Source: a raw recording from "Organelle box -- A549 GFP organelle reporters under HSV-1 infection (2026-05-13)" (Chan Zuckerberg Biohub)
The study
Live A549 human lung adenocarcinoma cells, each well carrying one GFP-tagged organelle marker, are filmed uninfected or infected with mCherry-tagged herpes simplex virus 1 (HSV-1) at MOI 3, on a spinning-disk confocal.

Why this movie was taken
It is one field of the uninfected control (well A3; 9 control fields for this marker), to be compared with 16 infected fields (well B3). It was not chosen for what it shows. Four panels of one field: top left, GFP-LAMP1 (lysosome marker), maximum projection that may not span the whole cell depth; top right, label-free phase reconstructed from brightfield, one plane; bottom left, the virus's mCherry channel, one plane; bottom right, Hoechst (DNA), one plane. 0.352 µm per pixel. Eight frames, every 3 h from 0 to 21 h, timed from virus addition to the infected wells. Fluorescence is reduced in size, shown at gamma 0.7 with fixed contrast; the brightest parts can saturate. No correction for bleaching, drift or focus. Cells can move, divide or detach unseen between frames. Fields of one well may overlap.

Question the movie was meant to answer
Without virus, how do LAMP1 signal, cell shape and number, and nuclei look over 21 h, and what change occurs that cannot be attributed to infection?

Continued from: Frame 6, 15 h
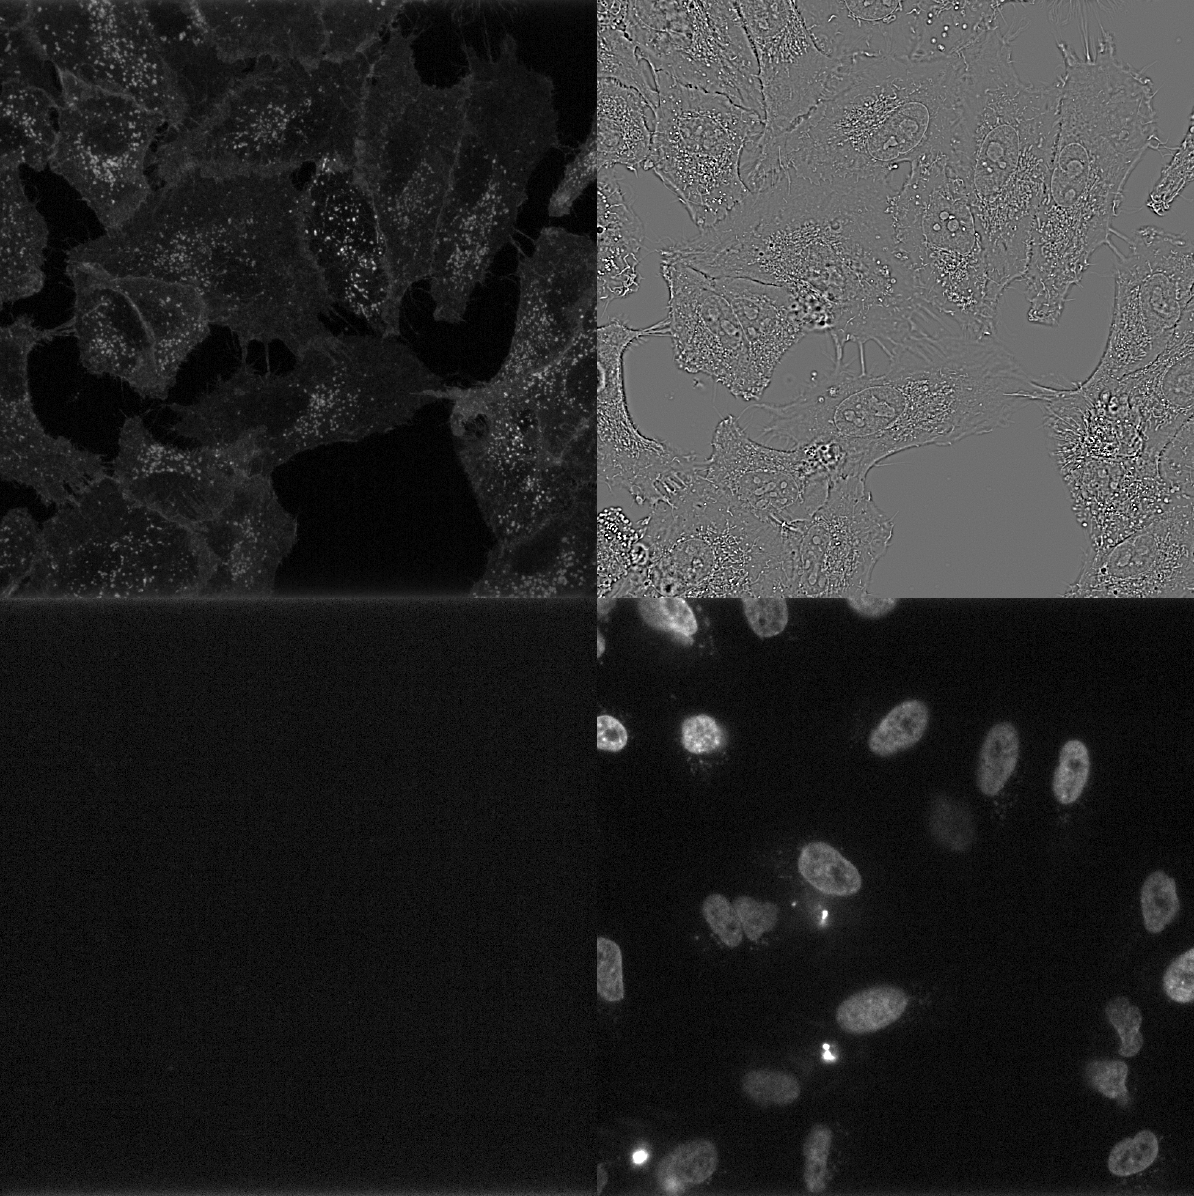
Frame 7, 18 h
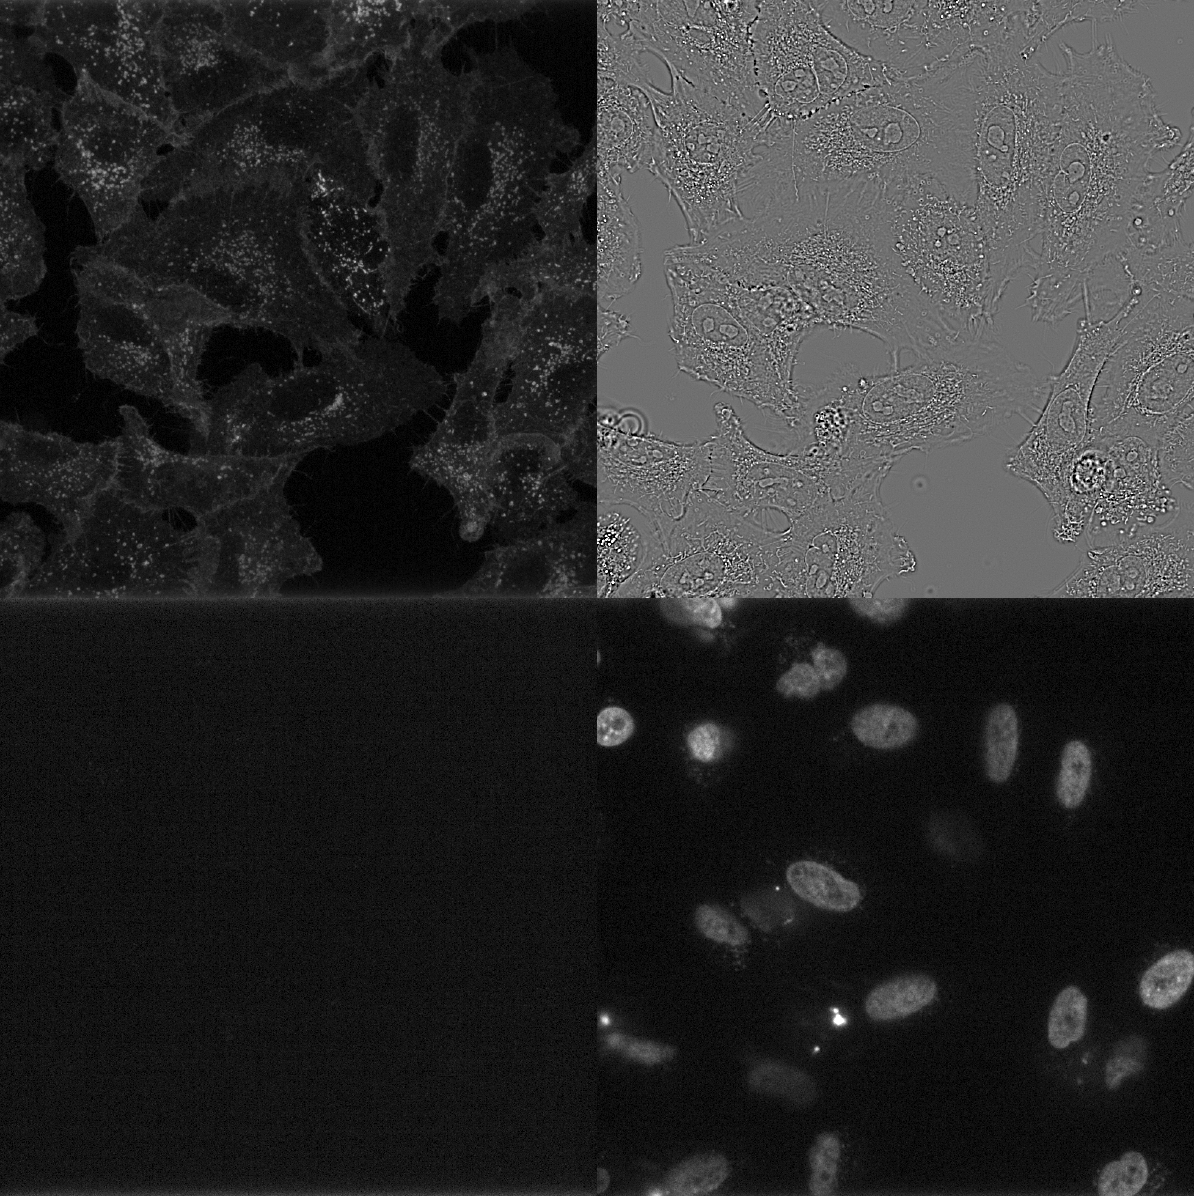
The island keeps rearranging while its older corpse loses almost all its bright DNA. That corpse, still visible as granules and vesicles, keeps only small Hoechst-bright specks. It now overlies the right-hand probable daughter, whose nucleus is dim and blurred, probably at another height. Digestion after engulfment fits, but so do dispersal and focus change, and no LAMP1-ringed phagosome is evident. The newer corpse has shifted about 12 µm and shed a bright fragment, so it too remains mobile, but the area of its bright DNA has hardly changed.

Near the top, a cell has moved in with two touching nuclei. Each has its own outline and nucleoli in phase, so a single lobed nucleus is less likely. It may be the single-nucleus cell seen there at 15 h after division, but without a clear LAMP1 border between them, a binucleate cell is possible.

In the right-hand island, one cell has stretched and its neighbour bears edge blebs; a round granular body lies between them, with faint Hoechst specks. This may be early damage or debris, not established death. Survivors' LAMP1 stays punctate and mCherry empty, so none of this needs virus.

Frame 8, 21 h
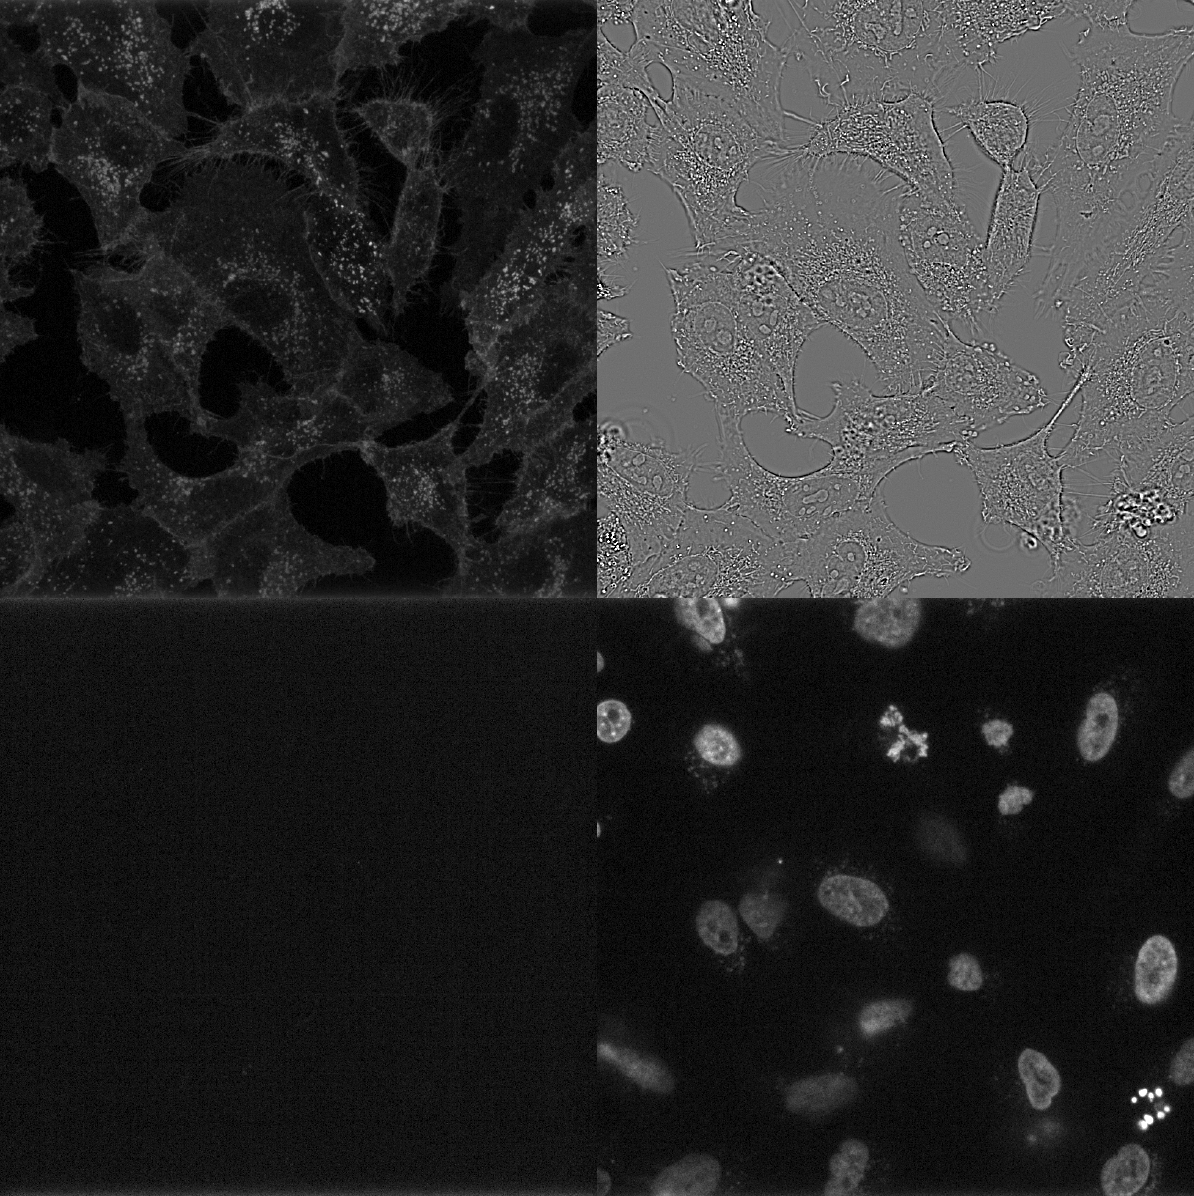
Division outpaces death in this interval, still without virus. Two cells have probably divided. Where one elongated nucleus of about 330 µm² lay right of centre, two small, spiky-edged cells carry compact, crinkled nuclei of about 120 µm² each and stay joined by a narrow neck. The lower central cell has likewise been replaced by two smaller cells. LAMP1 puncta appear in each daughter.

The upper central cell's nucleus has become branching clumps of condensed DNA, its nucleoli and nuclear outline have gone, and its margin draws back onto fibres. This is probably early mitosis, perhaps with an abnormal, three-armed chromosome layout; early apoptosis is less likely but possible. The cell with two touching nuclei has left its place, opening a gap; it may have crawled out of the field or detached.

In the right-hand island, separate Hoechst-bright spheres in a blebbed body indicate a new apoptotic corpse, probably the cell blebbing at 18 h. The corpse below the centre remains as a granular body against the lower of the new daughters, but its bright DNA is down to a faint speck. The older one persists as vesicles over the right-hand daughter, without clear LAMP1 rings.

Survivors' LAMP1 stays punctate, its brightest puncta at about half their 0 h level, and mCherry stays empty. Rounding-related shape changes, small or condensed nuclei, blebbing, turnover and LAMP1 dimming cannot alone indicate infection.

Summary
A549 cells adhere, migrate and divide as loose islands, while lysosomes carrying LAMP1 stay dispersed or gather near nuclei according to each cell's shape. At 0 h a rounded cell with crescent DNA and a pyknotic body were already present. By 3 h an apoptotic-looking corpse lay in the central island, and neighbours covered its ground by 6 h. Cells then pulled apart and exchanged neighbours (9–18 h), nuclei moving up to about 42 µm in 3 h, trailing retraction fibres and crossing much of the open space on the right.

A LAMP1-bright cell collapsed by 12 h; its remains moved and were still a granular body at 21 h, with almost no bright DNA. Another corpse was present in the right-hand island at 21 h. Probable daughter pairs appeared by 12 h (one), 15 h (one) and 21 h (two), when another cell held condensed, branching chromatin. Division from start to finish, engulfment and the cause of death were never seen directly. The mCherry channel stayed empty, as expected without virus.

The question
The movie answers partly. Without virus, most survivors keep punctate LAMP1, spread bodies and oval nuclei throughout. LAMP1 dims steadily: the brightest 1% of signal within cells falls by about half from 0 to 21 h, and by 47–59% in three other fields of this well. Bleaching, focus and real loss cannot be separated. Live nuclei number roughly two dozen at both ends, because division and entry offset death and exit, while cells spread from about 63% to 74% of the field.

Changes that cannot be attributed to infection are apoptotic-looking death (3, 12, 21 h), paired small nuclei (12, 15, 21 h), condensed chromatin (21 h), retraction, gap opening and closing, perinuclear Hoechst dots and LAMP1 dimming. An empty mCherry channel is weak evidence early: in one infected field it rose above control only from 12 h. That field also developed hollow, rim-stained nuclei, not seen here, as expected when HSV-1 pushes host chromatin to the nuclear edge (PMC5378911). Fields of one well with 3 h gaps cannot give rates or replace independent replicates; infected wells must exceed this background.

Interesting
1. Faint Hoechst dots around nuclei are scarce at 0–3 h, clear from 6 h and commonest at 15 and 21 h. They sit on LAMP1 puncta: LAMP1 at the dots is about 1.7 times that 3 µm away, and other control fields agree. Lysosomes probably hold dye, digested DNA or autofluorescent material; mitochondrial DNA or mycoplasma fit less well. The increase and overlap are fairly sure, the cause is not. Test with no-Hoechst wells, bafilomycin, a DNase-II block and a mycoplasma assay.

2. A cell right of centre, probably the same one from 0 to 21 h, keeps coarse, relatively bright LAMP1 puncta and a dim Hoechst nucleus while its neighbours move. Lysosomal stress with dye efflux is possible, but height is a strong alternative. Its nucleoli are sharp in the phase plane, though that need not be the Hoechst plane. Test with z-stacks, an ABCG2 inhibitor, and LysoTracker or galectin-3.

3. The upper central cell at 21 h has condensed, branching DNA yet remains spread. Other control fields show clear metaphase and prometaphase chromosomes in cells that have not fully rounded, so mitosis is the likelier reading and incomplete rounding need not mean damage. The three-armed layout may be a multipolar or disturbed spindle; Hoechst and light can cause DNA damage and arrest (PMC6123973). Confidence is moderate for mitosis, low for abnormality. Test with imaging every 5 min, phospho-histone H3, a caspase reporter, and no-Hoechst and reduced-light controls.

